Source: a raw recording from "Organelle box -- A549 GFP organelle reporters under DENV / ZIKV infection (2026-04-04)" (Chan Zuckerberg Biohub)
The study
Live A549 human lung adenocarcinoma cells, each well carrying one GFP-tagged organelle marker (LAMP1, GOLGA2, NCLN, EDC4, PNPLA2, RPL36 or PEX3), were imaged in 3D on a spinning-disk confocal, uninfected or infected with Dengue or Zika virus, generally one well per condition.

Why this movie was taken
It is one field of the Zika-infected PNPLA2 well (A6; 9 fields, which may overlap and are not independent replicates), part of a collection comparing organelle reporters across the three conditions. It was not chosen for what it shows and may be uneventful. Left: GFP-tagged PNPLA2, a lipid droplet marker, as a maximum projection that may not span the cells' whole depth (gamma 0.7, fixed contrast, brightest parts can saturate). Right: label-free phase of the same field, one plane. No channel reports which cells are infected. Five frames, at 0, 6, 12, 18 and 24 h after the first; filming began a few hours after virus was added, exact delay and dose not given. 0.352 µm per pixel. Cells can move, divide or detach unseen between frames. No correction for bleaching, drift or focus.

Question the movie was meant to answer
Do the PNPLA2-GFP signal and the cells' number, shape or appearance change over 24 h in a Zika-exposed well, and if so, how?

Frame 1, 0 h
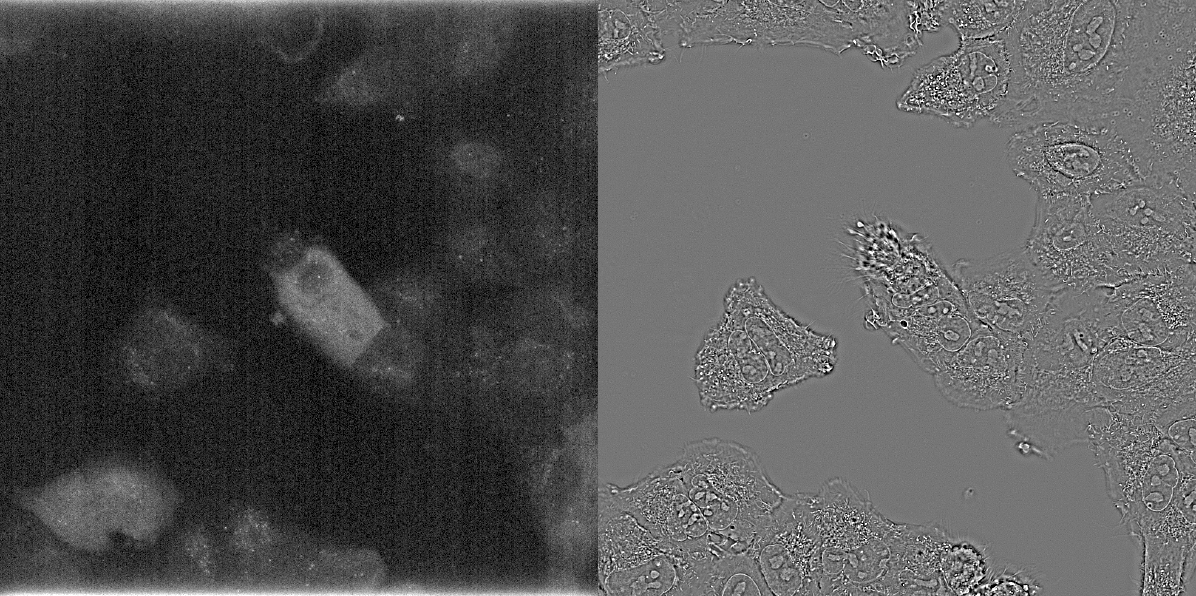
These A549 lung epithelial cells carry GFP on PNPLA2 (adipose triglyceride lipase), which cuts the first fatty acid from stored triglyceride. The enzyme is known to move between cytosol, ER and lipid droplet surfaces, where its coactivator CGI-58 switches it on, so the tag can report both enzyme abundance and where it sits. Zika builds its replication compartments from ER membrane, the same membrane that gives rise to droplets; in human neural cells it raises droplet stores and lowers this lipase (PMC9992922). The experiment asks whether the lipase or the cells change as infection could proceed.

A few hours after virus was added, most cells look healthy: they lie flat in contacting sheets around open substrate, with clear nuclei and nucleoli. A small island, probably two cells, sits alone in the gap. PNPLA2 level varies greatly between cells. Two patches stand out with diffuse signal and few puncta. Phase shows two nuclei in one and probably two in the close-up patch, so each is probably a pair of touching cells or a binucleate cell. The clearest nucleus in the close-up is as bright as the cytoplasm except at its nucleolus, suggesting that much of the tagged enzyme, or a GFP fragment, is soluble and enters nuclei; a rounded dimmer zone beside it could be a second nucleus or an organelle cluster. Dimmer cells show small perinuclear puncta, plausibly droplets, though no lipid dye confirms this. The cell capping the bright patch has a ruffled, spiky margin, and a few cells at the lower edge look rounded and granular; either could reflect motility, division or stress, and neither identifies infection.

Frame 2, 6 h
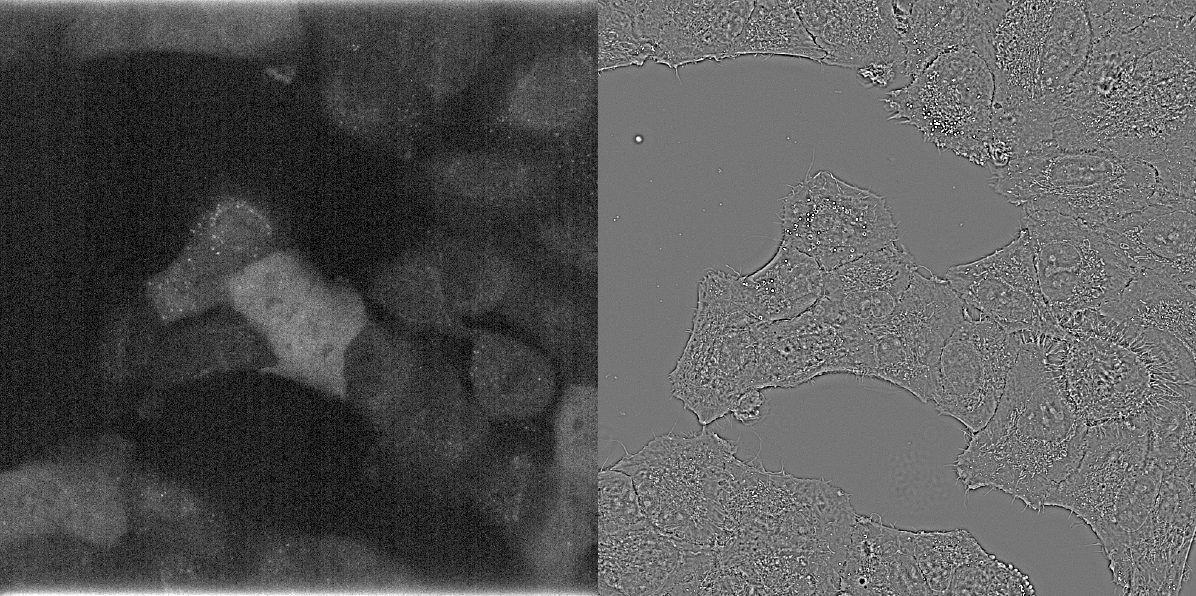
The epithelium is closing its gap rather than failing: bare substrate falls from about 44% to 28% of the field. The isolated island now touches the group holding the brightest PNPLA2 patch, and their bridge reaches the lower sheet. Crawling and spreading, probably driven by lamellipodia and new cell-cell contacts, would explain this. The ruffled cell seen earlier is no longer recognisable; flat cells occupy that leading end, so its spikes were probably transient. No widespread rounding or loss is visible.

The bright patch, if the same one, has spread by roughly half while its average PNPLA2 brightness is unchanged and still diffuse. It clearly contains two nuclei, with part of a border between them, so it is probably two attached cells. Since two nuclei were probably there at 0 h, no division within this interval is needed. The dimmer cells beside it carry distinct puncta, some near the cell edge, while phase shows coarse granules there: plausibly lipase on lipid droplets, though other cells may have moved in. The typical cell is only slightly brighter, which could mean more enzyme or a focus shift; cells of moderate PNPLA2 level also now occupy the upper border, by entry or increased expression. Nothing here is specific to Zika.

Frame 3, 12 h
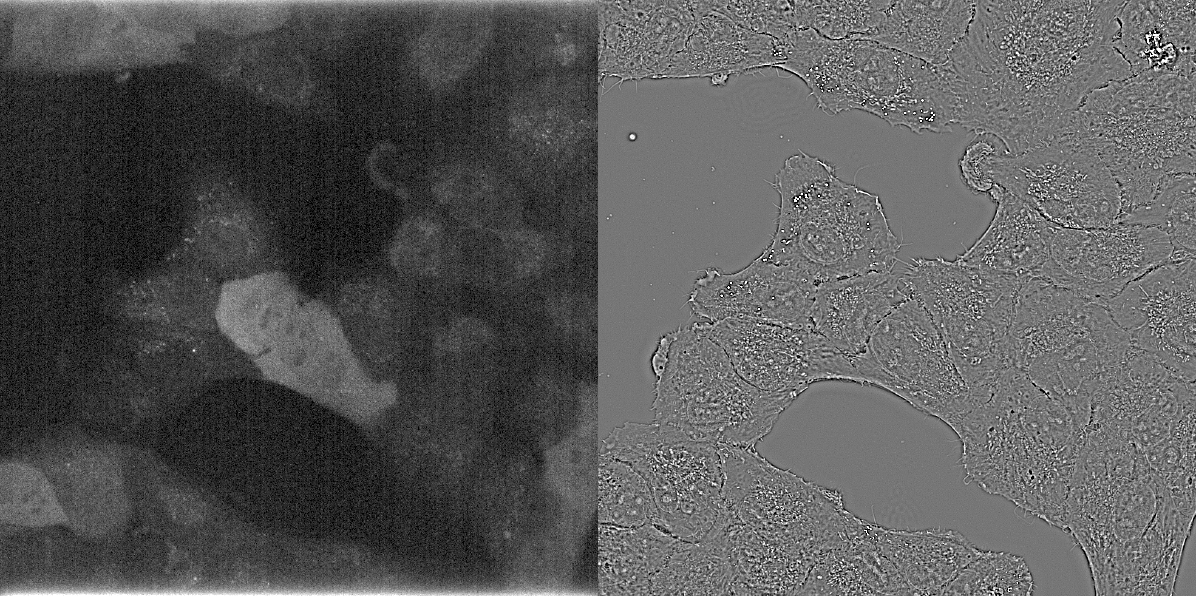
The brightest PNPLA2 patch now reads plainly as two attached cells. Clefts notch it from both sides, phase shows a complete border crossing it, and each half has its own nucleus and dark nucleolar spots. They could be sisters that inherited a similar enzyme pool, though the half farther from the lower opening is now about a third brighter, through unequal thickness or level. The signal reaches into the nuclei and spares the nucleoli, so the tagged lipase, or a GFP fragment, seems largely soluble there.

The neighbouring punctate cells have flattened, and their puncta look fainter and more scattered. Droplets may have shrunk or released lipase, though spreading or focus could explain it too. The typical cell's diffuse signal has not kept rising, but bright PNPLA2 cells with sharp borders now fill one end of the upper margin, having probably moved in or raised expression.

The epithelium keeps healing: the thin contact with the lower sheet has widened, and bare substrate falls from about 28% to 22% of the field. A curled, weakly PNPLA2-positive protrusion, probably a folded lamella, and one refractile cluster are local changes; no widespread cytopathic effect is visible.

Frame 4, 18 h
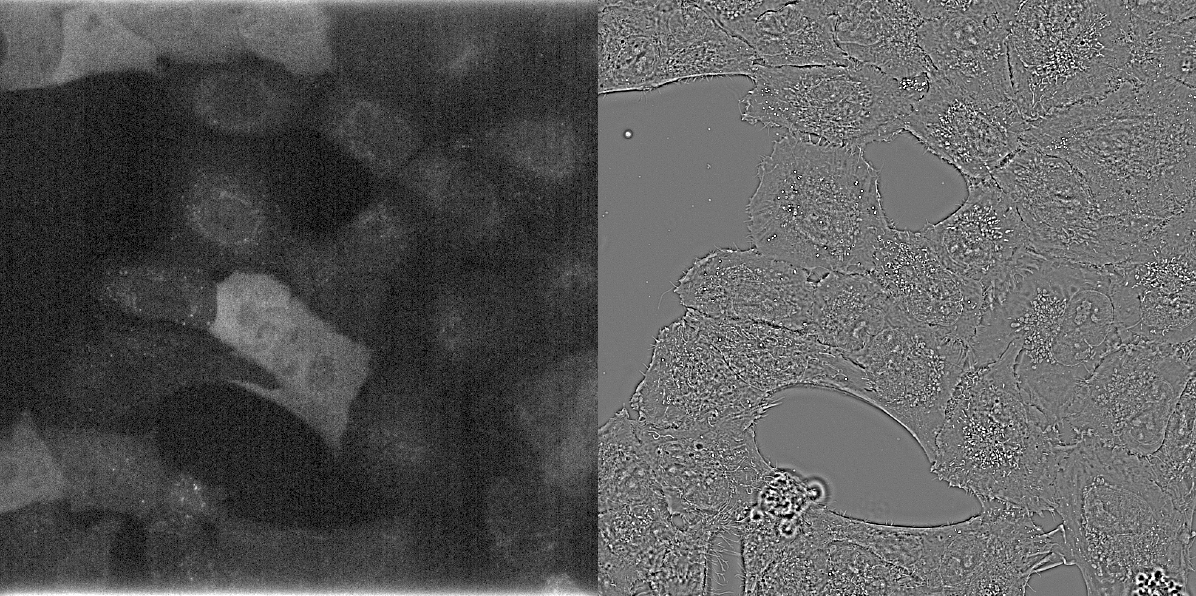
The epithelium has bridged its main gap: the punctate cell at the tip of the middle group has met the upper sheet, enclosing a small hole, and cells have nearly sealed one end of the lower opening. Bare substrate falls from about 22% to 14% of the field. Crawling and new adhesions probably do this, so the sheet remains motile. The curled protrusion is gone, consistent with a transient lamella.

The bright pair keeps its high diffuse PNPLA2. Each cell has a rounded dimmer zone, but in phase this lies over a cluster of granules beside the nucleus: packed organelles probably displace the soluble lipase there, and which organelles is unknown. The nuclei themselves still carry strong signal, sparing the nucleoli. The cell farther from the lower opening is now about half again as bright as its partner. In the punctate neighbours, puncta now lie mainly around the nucleus, plausibly from lipase-bearing droplets moving inward, though focus could contribute. The typical cell's diffuse signal falls by about a quarter, as thinning, focus or less enzyme could produce, while bright cells spread farther along the upper border.

A refractile, blebbed cell beside the lower opening, with speckled PNPLA2, looks to be dying, probably by apoptosis; another refractile cluster lies at the lower border. Zika could cause this, but so could ordinary turnover; most neighbours remain flat and attached.

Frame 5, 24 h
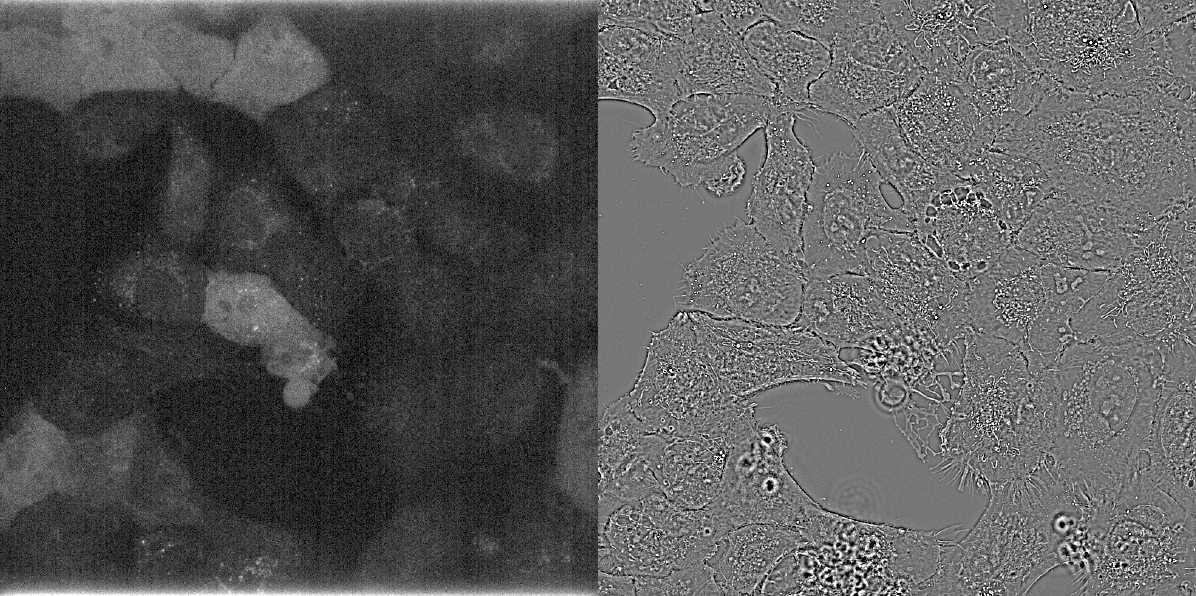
Cell injury is now competing with gap closure. One half of the bright PNPLA2 pair, next to the lower opening, has shrunk from a smooth sheet into a narrow, lumpy body with a rounded bleb, and the pair's joint footprint drops by about a third; phase shows coarse vesicles and thin strands, probably retraction fibres. Its partner stays spread, but both now carry bright PNPLA2 puncta in a once nearly uniform signal. The lipase may have moved onto droplets, though it could also be aggregating or trapped in lysosomes as the cells become stressed.

Several other cells are altered. Near the former upper hole, clear pockets parted by thin septa ring one cell body: large vacuoles, or gaps opened as it pulled away from its neighbours. Cells along the lower border are packed with coarse vesicles or refractile granules. Other fields of this Zika well show similar pockets and granular cells at the same time, whereas three fields of the uninfected well stay almost free of them, so ordinary turnover, offered at 18 h, is less convincing. Zika causes ER-derived vacuoles and death in other work (PMC6971992), so infection is plausible, but with one well per condition and no viral marker it is unproven.

Most cells remain attached and have nearly filled the upper hole, and bare substrate still falls, from about 14% to 10% of the field; the lower opening persists and widens slightly where the injured cell withdrew. PNPLA2 shows no uniform rise or fall across the field.

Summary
PNPLA2 (ATGL) starts triglyceride breakdown at lipid droplets but also resides in cytosol and ER, so its GFP tag reports both abundance and location. In this Zika-exposed A549 well, the epithelium kept closing its gaps: bare substrate fell from about 44% of the field at 0 h to 28, 22, 14 and 10% at 24 h. Contacting sheets and a small island were joined by 6 h, and by 18 h cells had bridged the main gap, probably by crawling, spreading and dividing. PNPLA2 varied greatly between cells throughout. The brightest patch held mostly diffuse enzyme, in nuclei as well as cytoplasm; it probably had two nuclei from 0 h and was plainly two attached cells by 12 h, one brighter than the other. Dimmer neighbours carried puncta whose prominence and position varied. Isolated refractile cells were present early, and a blebbed, probably dying cell appeared at 18 h. By 24 h several cells were vesicle-packed, granular or ringed by clear pockets, and one of the bright pair had shrunk, blebbed and, like its partner, gained puncta. Most cells stayed attached.

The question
Partly answered. PNPLA2 shows no uniform rise or fall. The typical cell's diffuse signal rose slightly to 12 h, then fell by about 30% by 24 h; two other Zika fields also dimmed, while three uninfected fields broadly held or rose, but focus and cell thickness are uncontrolled. The clearest local change is diffuse to partly punctate signal in the bright pair between 18 and 24 h; brighter cells also collected along the upper border from 6 h, through entry, division or expression. Cells covered more substrate throughout, as in the uninfected fields, but migration across the field edges prevents a true count of growth. Flat morphology dominated until 12 h; retraction, blebbing and vesiculation appeared in a minority at 18 and especially 24 h. At 24 h coarse, refractile texture covered 4.5–7% of cell area in three Zika fields against 1.3–2% in three uninfected ones. This favours an effect of the virus, but there is one well per condition and no infection marker.

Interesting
1. Bright partners diverge: at 24 h one has collapsed while the other stays spread, though both gained puncta. Lipase relocation might precede injury, or both might reflect stress. Low confidence from one pair; test with minute-scale imaging, lipid-droplet and lysosome dyes, and a caspase reporter.

2. Altered cells may differ in kind. Near the former upper hole, clear, septate pockets ring a cell body with weak PNPLA2 and scattered puncta; a lower-border cell has smaller, crowded vesicles in a region of brighter puncta. The pockets could be swollen ER or endosomes, or spaces between a retracting cell and its neighbours; the crowded vesicles could be droplet-rich. The pockets recur in other fields of this well. Moderate confidence in the difference, low in identity; stain membrane, ER, LAMP1, neutral lipid and Zika NS3 or double-stranded RNA.

3. Bright PNPLA2 cells often adjoin one another, especially along the upper border at 18–24 h. Inherited transgene expression in clonal patches could explain this; adjoining bright cells also occur in uninfected fields. Moderate confidence; test by lineage tracking, and ask whether tag level predicts injury using matched uninfected wells.

